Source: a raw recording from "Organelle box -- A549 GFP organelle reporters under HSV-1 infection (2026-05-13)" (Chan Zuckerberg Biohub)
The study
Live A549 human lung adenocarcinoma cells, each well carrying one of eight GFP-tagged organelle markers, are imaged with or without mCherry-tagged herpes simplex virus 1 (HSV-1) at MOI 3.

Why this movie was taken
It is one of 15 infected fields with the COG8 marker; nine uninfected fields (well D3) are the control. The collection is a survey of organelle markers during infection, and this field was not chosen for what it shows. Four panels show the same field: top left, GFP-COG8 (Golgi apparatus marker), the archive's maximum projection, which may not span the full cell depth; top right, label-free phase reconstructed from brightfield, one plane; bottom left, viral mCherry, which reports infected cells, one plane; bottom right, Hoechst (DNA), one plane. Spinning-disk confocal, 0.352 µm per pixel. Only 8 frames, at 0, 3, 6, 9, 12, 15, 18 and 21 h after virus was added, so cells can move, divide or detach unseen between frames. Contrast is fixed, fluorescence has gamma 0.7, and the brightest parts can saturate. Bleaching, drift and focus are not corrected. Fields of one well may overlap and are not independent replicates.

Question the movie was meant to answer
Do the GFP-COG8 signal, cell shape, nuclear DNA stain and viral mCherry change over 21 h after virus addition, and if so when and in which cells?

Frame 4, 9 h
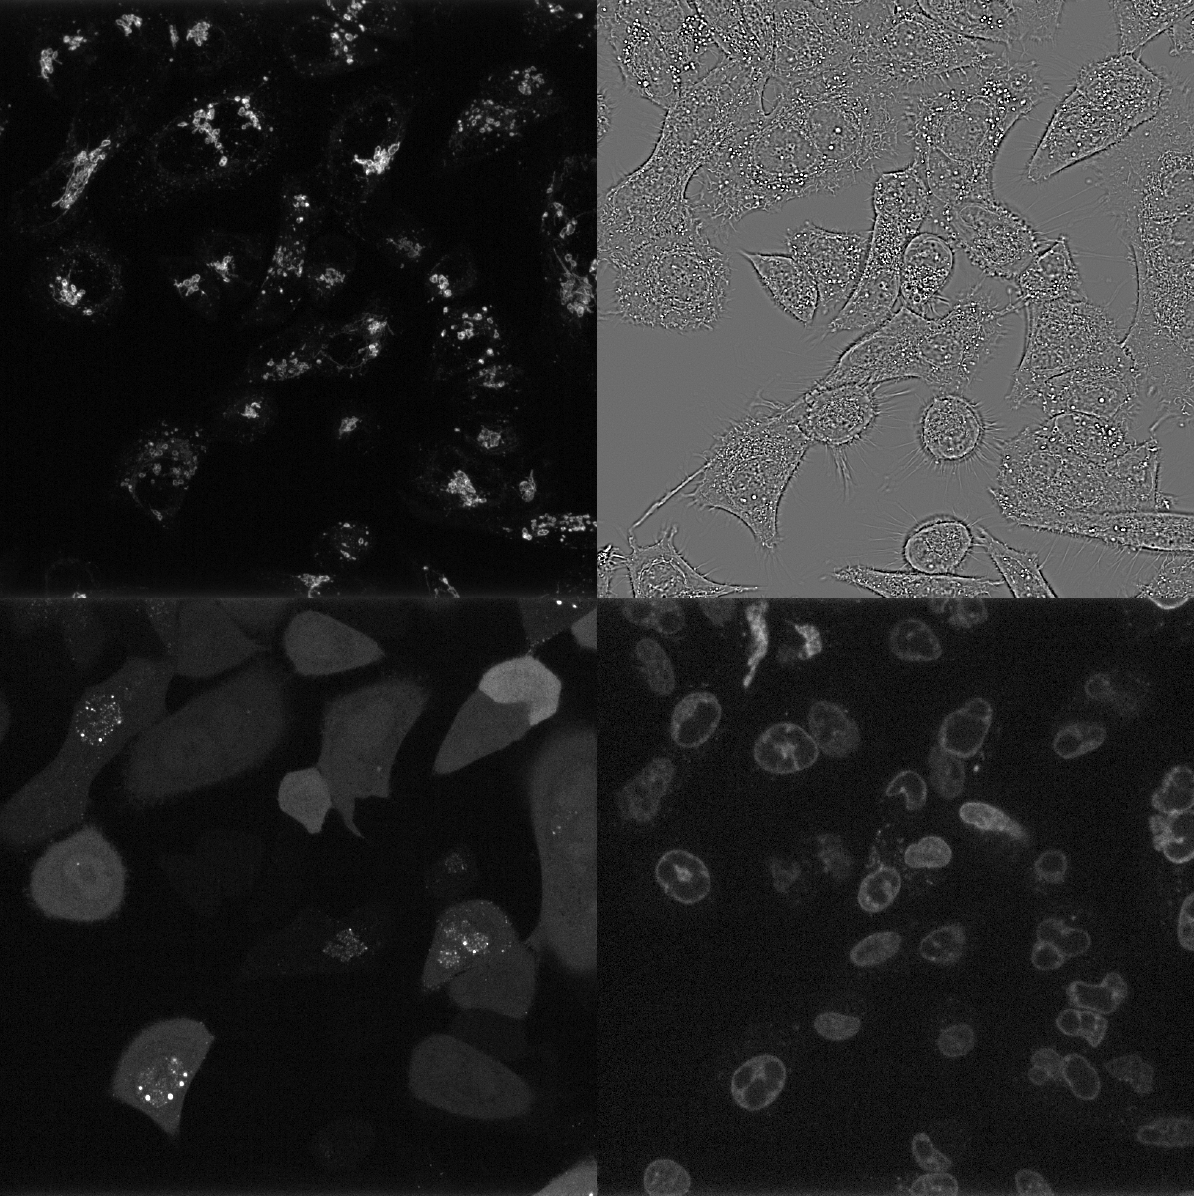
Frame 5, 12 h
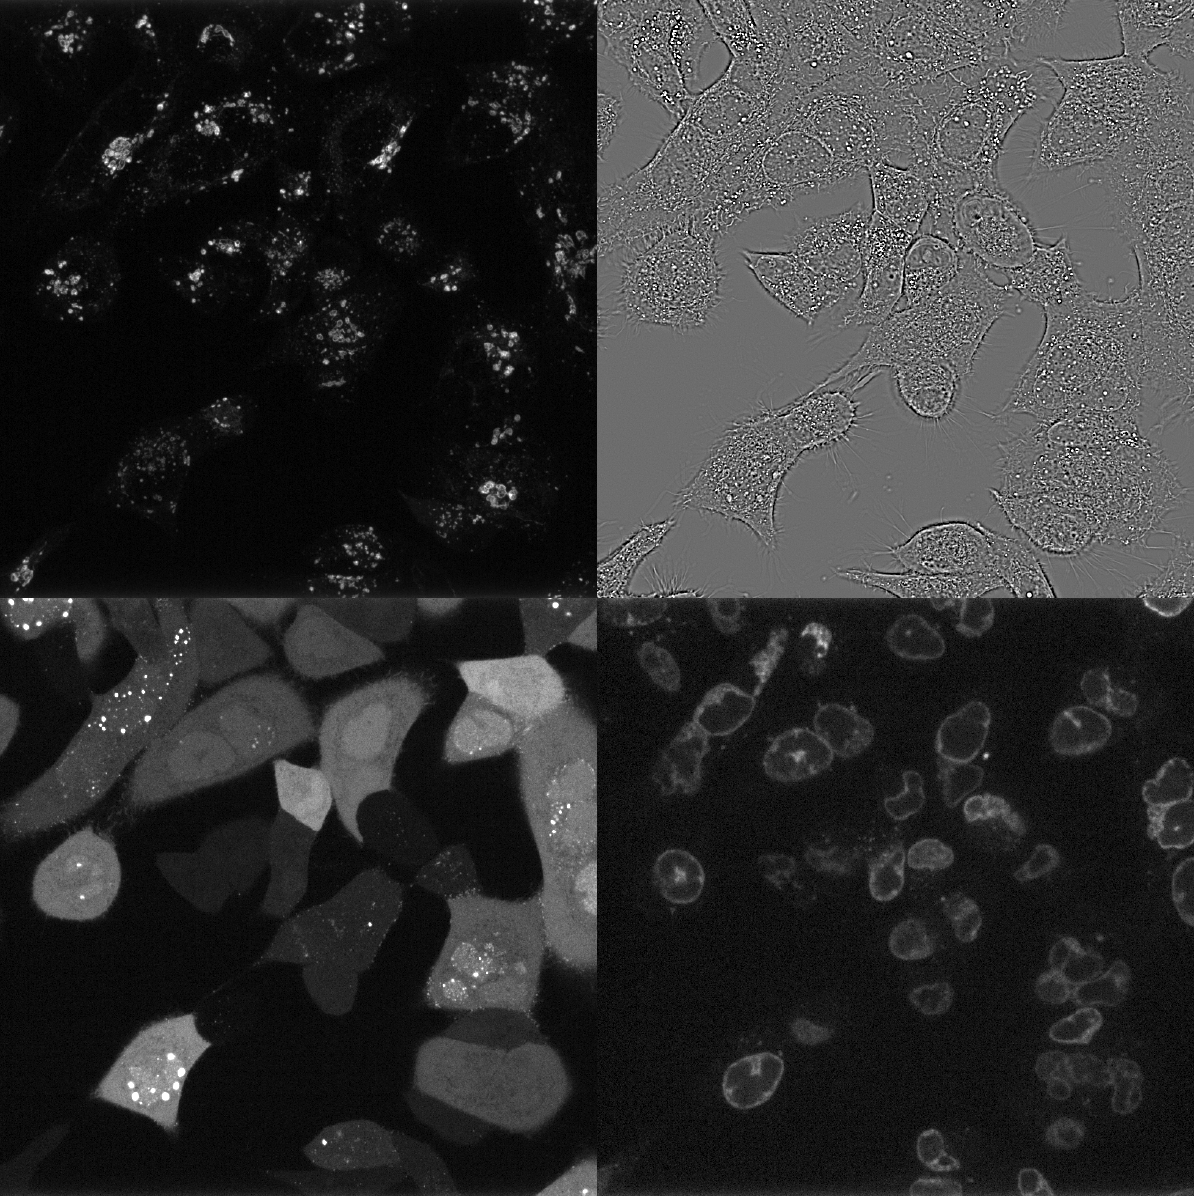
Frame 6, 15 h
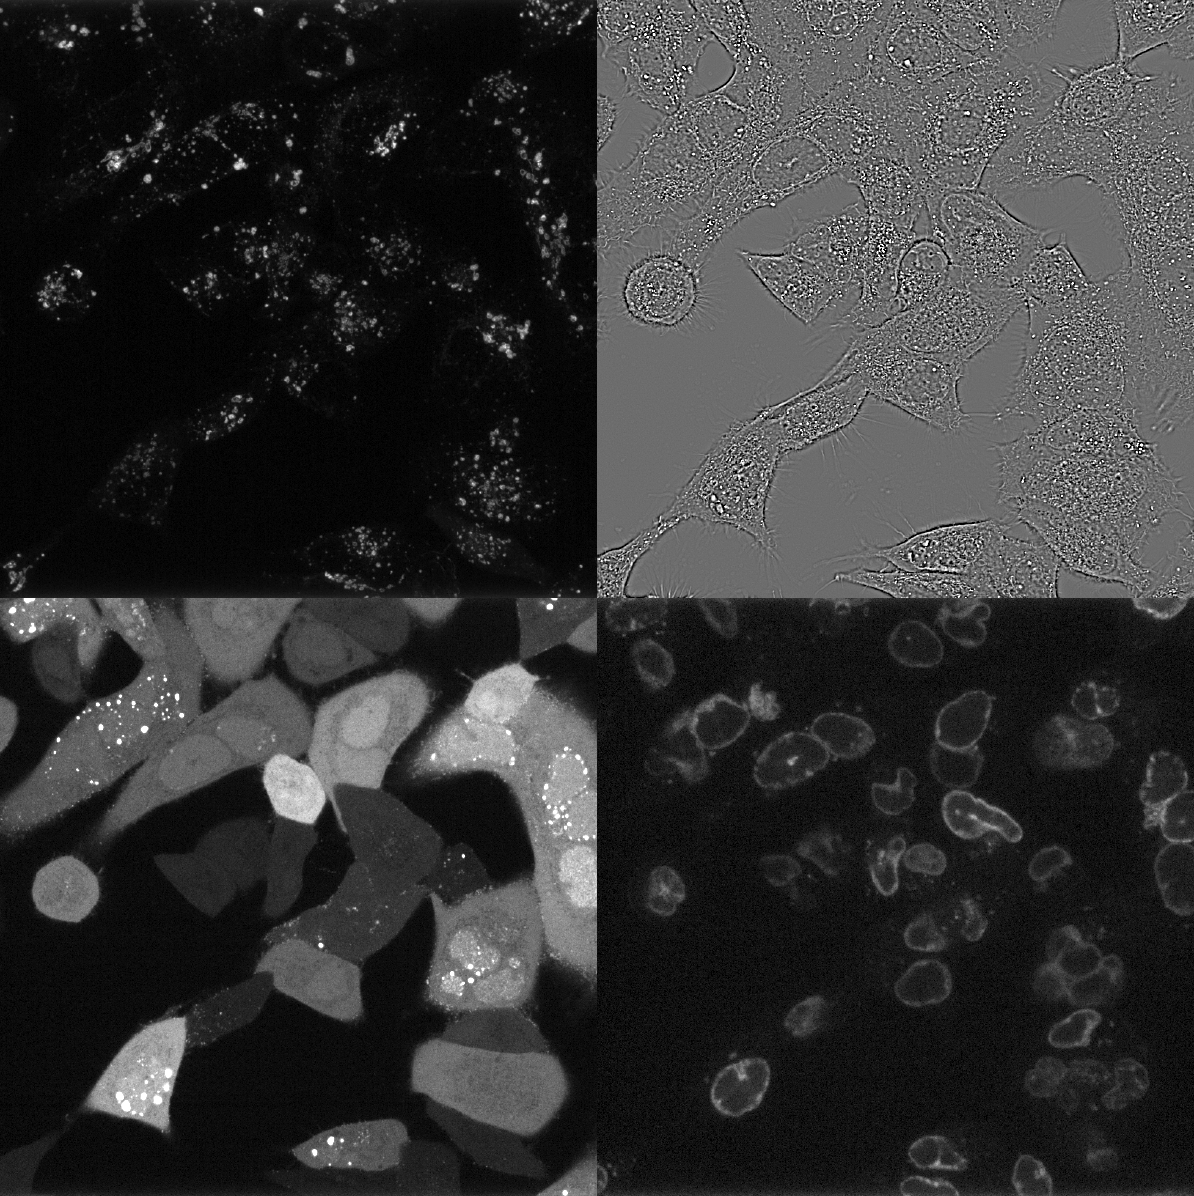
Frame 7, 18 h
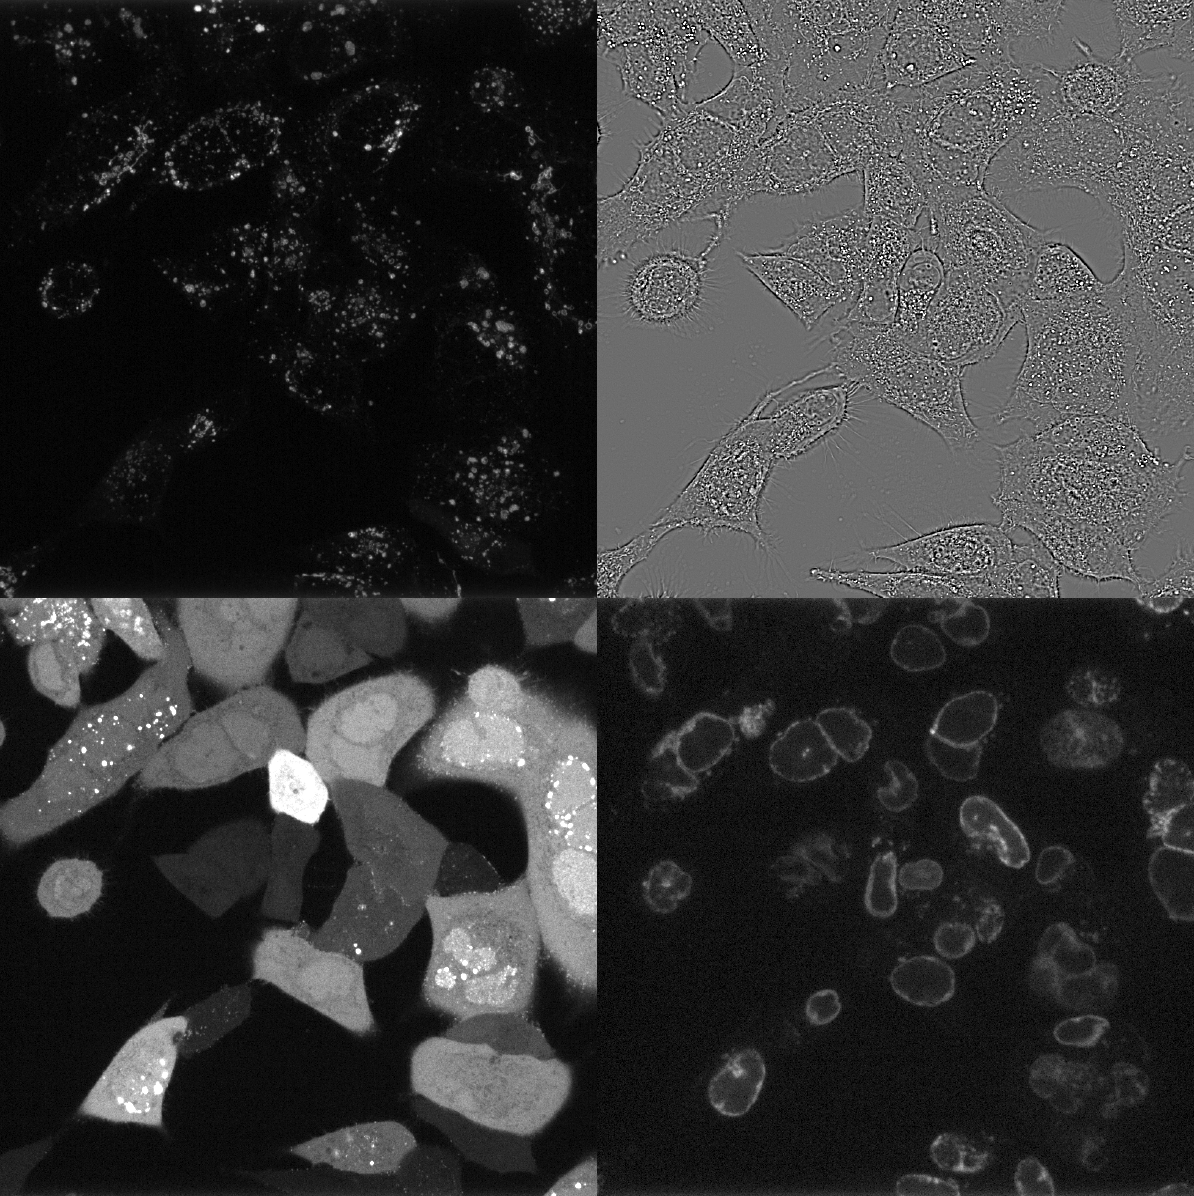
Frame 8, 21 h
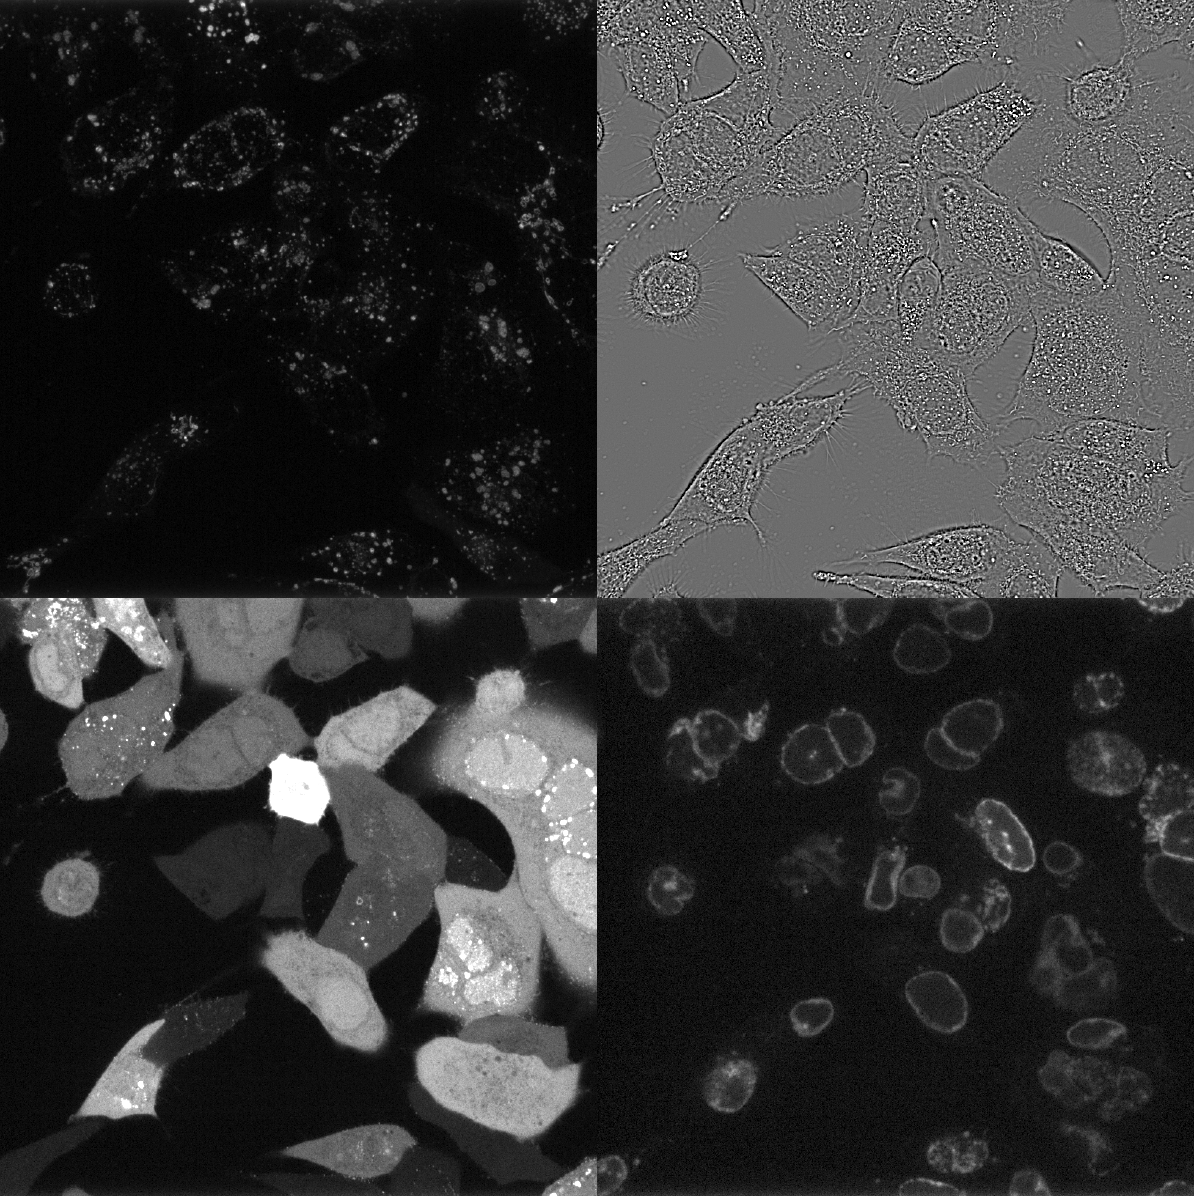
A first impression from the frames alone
Infected cells split into punctate and smooth mCherry classes that do not follow expression level and largely persist for 12 h. Seen: at 9 h the central cell carries a tight cluster of nuclear mCherry puncta while its diffuse signal is barely above background. The lower-right cell and the small upper-middle cell reach very high, even saturating, mCherry by 21 h and look mostly smooth throughout. If puncta were only a later or brighter stage of one programme, the brightest cells should have passed through them and the dimmest should not lead. Inference: puncta and diffuse protein may report separable steps, such as capsid or tegument assembly against expression, or the stock may contain genomes in which the tag is free or assembly is defective. Alternatives are different focal depth of nuclei in one plane, saturation hiding puncta, and puncta that came and went between frames.

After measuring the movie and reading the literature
Viral red dots do not track red brightness
In cells infected with a red-tagged herpesvirus, having bright red dots in the nucleus did not depend on how strongly the nucleus glowed: 19 of 37 nuclei followed from 9 to 21 hours had no detected dots, including 8 of the 10 brightest, but the tagged protein is unknown, so this may reflect the tag or virus stock.

Two tests this finding needs cannot be run here: identifying the tagged protein, and imaging the puncta through depth. The cause is therefore untested. What can be tested is whether nuclear puncta follow the overall mCherry level, and whether cells keep their pattern.

They do not follow it. Across four infected fields of one well, 10 of 56 mCherry-positive nuclei are punctate at 9 h and 42 have no spot, with equal diffuse medians (20.1 and 19.7). The same holds at each later time (p 0.48-0.95). The first reader's dim central cell is real (diffuse 8.7, puncta +209), but dim nuclei do not lead as a group: 5 of 28 dim and 5 of 28 brighter nuclei are punctate at 9 h. Of 37 nuclei followed through all five frames, 19 have no detected spot, 5 are always punctate and 13 are mixed; 8 of the 10 finally brightest are always smooth. Persistence is thus common, but two clean classes are not shown.

The mCherry is one plane, reduced in size, gamma-coded in 8 bits and video-compressed, so faint or out-of-plane puncta can be lost. Real puncta added to smooth nuclei at 9 h were recovered 41 of 41 times for three patterns and 31 of 41 for the faintest; at 21 h the faintest was found in 6 of 29. Hoechst sharpness is similar in both groups until 18 h but favours punctate nuclei at 21 h (p = 0.005). Late smoothness is the weaker part. Projection and averaging do not apply to this channel. GFP bleed-through is mostly within its null, and the uninfected field has no diffuse signal.

By appearance, nuclear specks and blobs, then cytoplasmic and edge dots, resemble VP26 capsid fusions and their aggregates (PMC3432071). An even fill resembles soluble reporter; a PRV study with one virus of each design shows both. I favour a tag or stock property at slightly under even odds, because VP26 fusions can give mixed phenotypes. One prediction in its favour failed: nuclei positive by 6 h are not smoother than the rest (15 of 18 against 42 of 56, p = 0.54). A real difference in assembly at equal expression remains open, and would be of interest beside the reported late-protein threshold.

What is left as new is modest: tracked live nuclei in which puncta and diffuse level are unrelated, for an unidentified tag (record). In this archive mCherry brightness or texture should not be read as infection stage until the construct is known.

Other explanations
1) Clonal virus with real cell-to-cell difference in capsid assembly or aggregation (about 30%). For: Hoechst rim/core does not clearly differ between P and S (p = 0.058 at 9 h, 0.80, 0.63). Against: PMC12153267 reports nucleocapsid maturation only above a late-protein threshold, and no level dependence is seen here. Whether mCherry reports late protein is unknown, so this is not a direct contradiction.
2) Timing only, puncta as a later stage (about 10%). For: 8 S-to-P, 16 S-to-I and 10 I-to-P links; 3 of 37 tracks start S and become P. Against: 19 of 37 stay S for 12 h while brightening; 10 nuclei are already P at 9 h at ordinary or low levels. Events between frames are unseen.
3) Single plane or focus (about 7%). Against: Hoechst edge sharpness does not differ between P and S at 9-18 h (p 0.45-0.98), and several smooth nuclei have crisp rims throughout. For: at 21 h P nuclei are sharper (p = 0.005). No z-stack, so puncta outside the plane of a sharp nucleus are not excluded.
4) Saturation or bright background masking (about 6% as the whole cause). Against: the 8 bright always-smooth tracks were already spot-free at 9 h, unsaturated, when three of four real patterns were recovered 41/41. For: faint puncta would be missed in 10 of 41 at 9 h and 23 of 29 at 21 h.
5) GFP or Hoechst bleed-through (about 2%). GFP at mCherry spots exceeds the shifted null in 1 of 16 cytoplasmic and 3 of 16 nuclear comparisons, small excesses; uninfected cells show almost none.

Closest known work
Nearest: PMC3432071 (opened in part), HSV-1 VP26 fluorescent fusions; nuclei scored none, single, grainy or aggregate over 4-12 h. Same: nuclear specks and aggregates, cell-to-cell differences, cytoplasmic capsids, particles in neighbours. Differs: fixed Vero cells, known tags, no tracking and no comparison of puncta with diffuse level in the passages read. Left as new: only the tracked lack of dependence on diffuse level in live cells, for an unidentified tag.
PMC4664988 (opened in part): review; PRV VP26-mCherry gives intranuclear capsids and aggregates; VP26 fusions give mixed plaque sizes and suspected compensatory changes. Differs: plaque size, not puncta against soluble signal.
PMC3116869 (opened in part): PRV VP26-mRFP (nuclear, punctate) and a second virus with cell-filling dTomato, a deliberate two-virus design.
PMC12153267 (opened in part): HSV-1 Us11-Venus; nucleocapsid maturation and progeny only above a late-protein threshold. Here puncta do not follow reporter level, but the reporter is unidentified.
PMC7948757, PMC12716837 (opened in part): HSV-1 VP26-eYFP capsids; no such split in the passages read. PMC5977239 (opened in part): HSV-2 VP26-mNeonGreen puncta and membrane signal, and occasional whole-cell fluorescence.

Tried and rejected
Early onset of smooth cells as evidence for a separate reporter: rejected, no different from base rate. Excluding nuclei with saturated pixels: dropped as the main test because it removes nuclei with saturating puncta (a check against). Nucleus-to-cytoplasm ratio of diffuse mCherry: higher in P at 9 h (1.43 vs 1.10, p = 0.0001), not at 12 or 15 h, and contaminated by unresolved puncta. Hoechst rim/core as stage marker: no clear difference. Co-localisation with GFP-COG8: not above null in general. Segmentation merges or splits lobed and multinucleate nuclei; the central and upper-left cells were followed by eye only, and in the central cell identity of the nucleus after 9 h is uncertain.

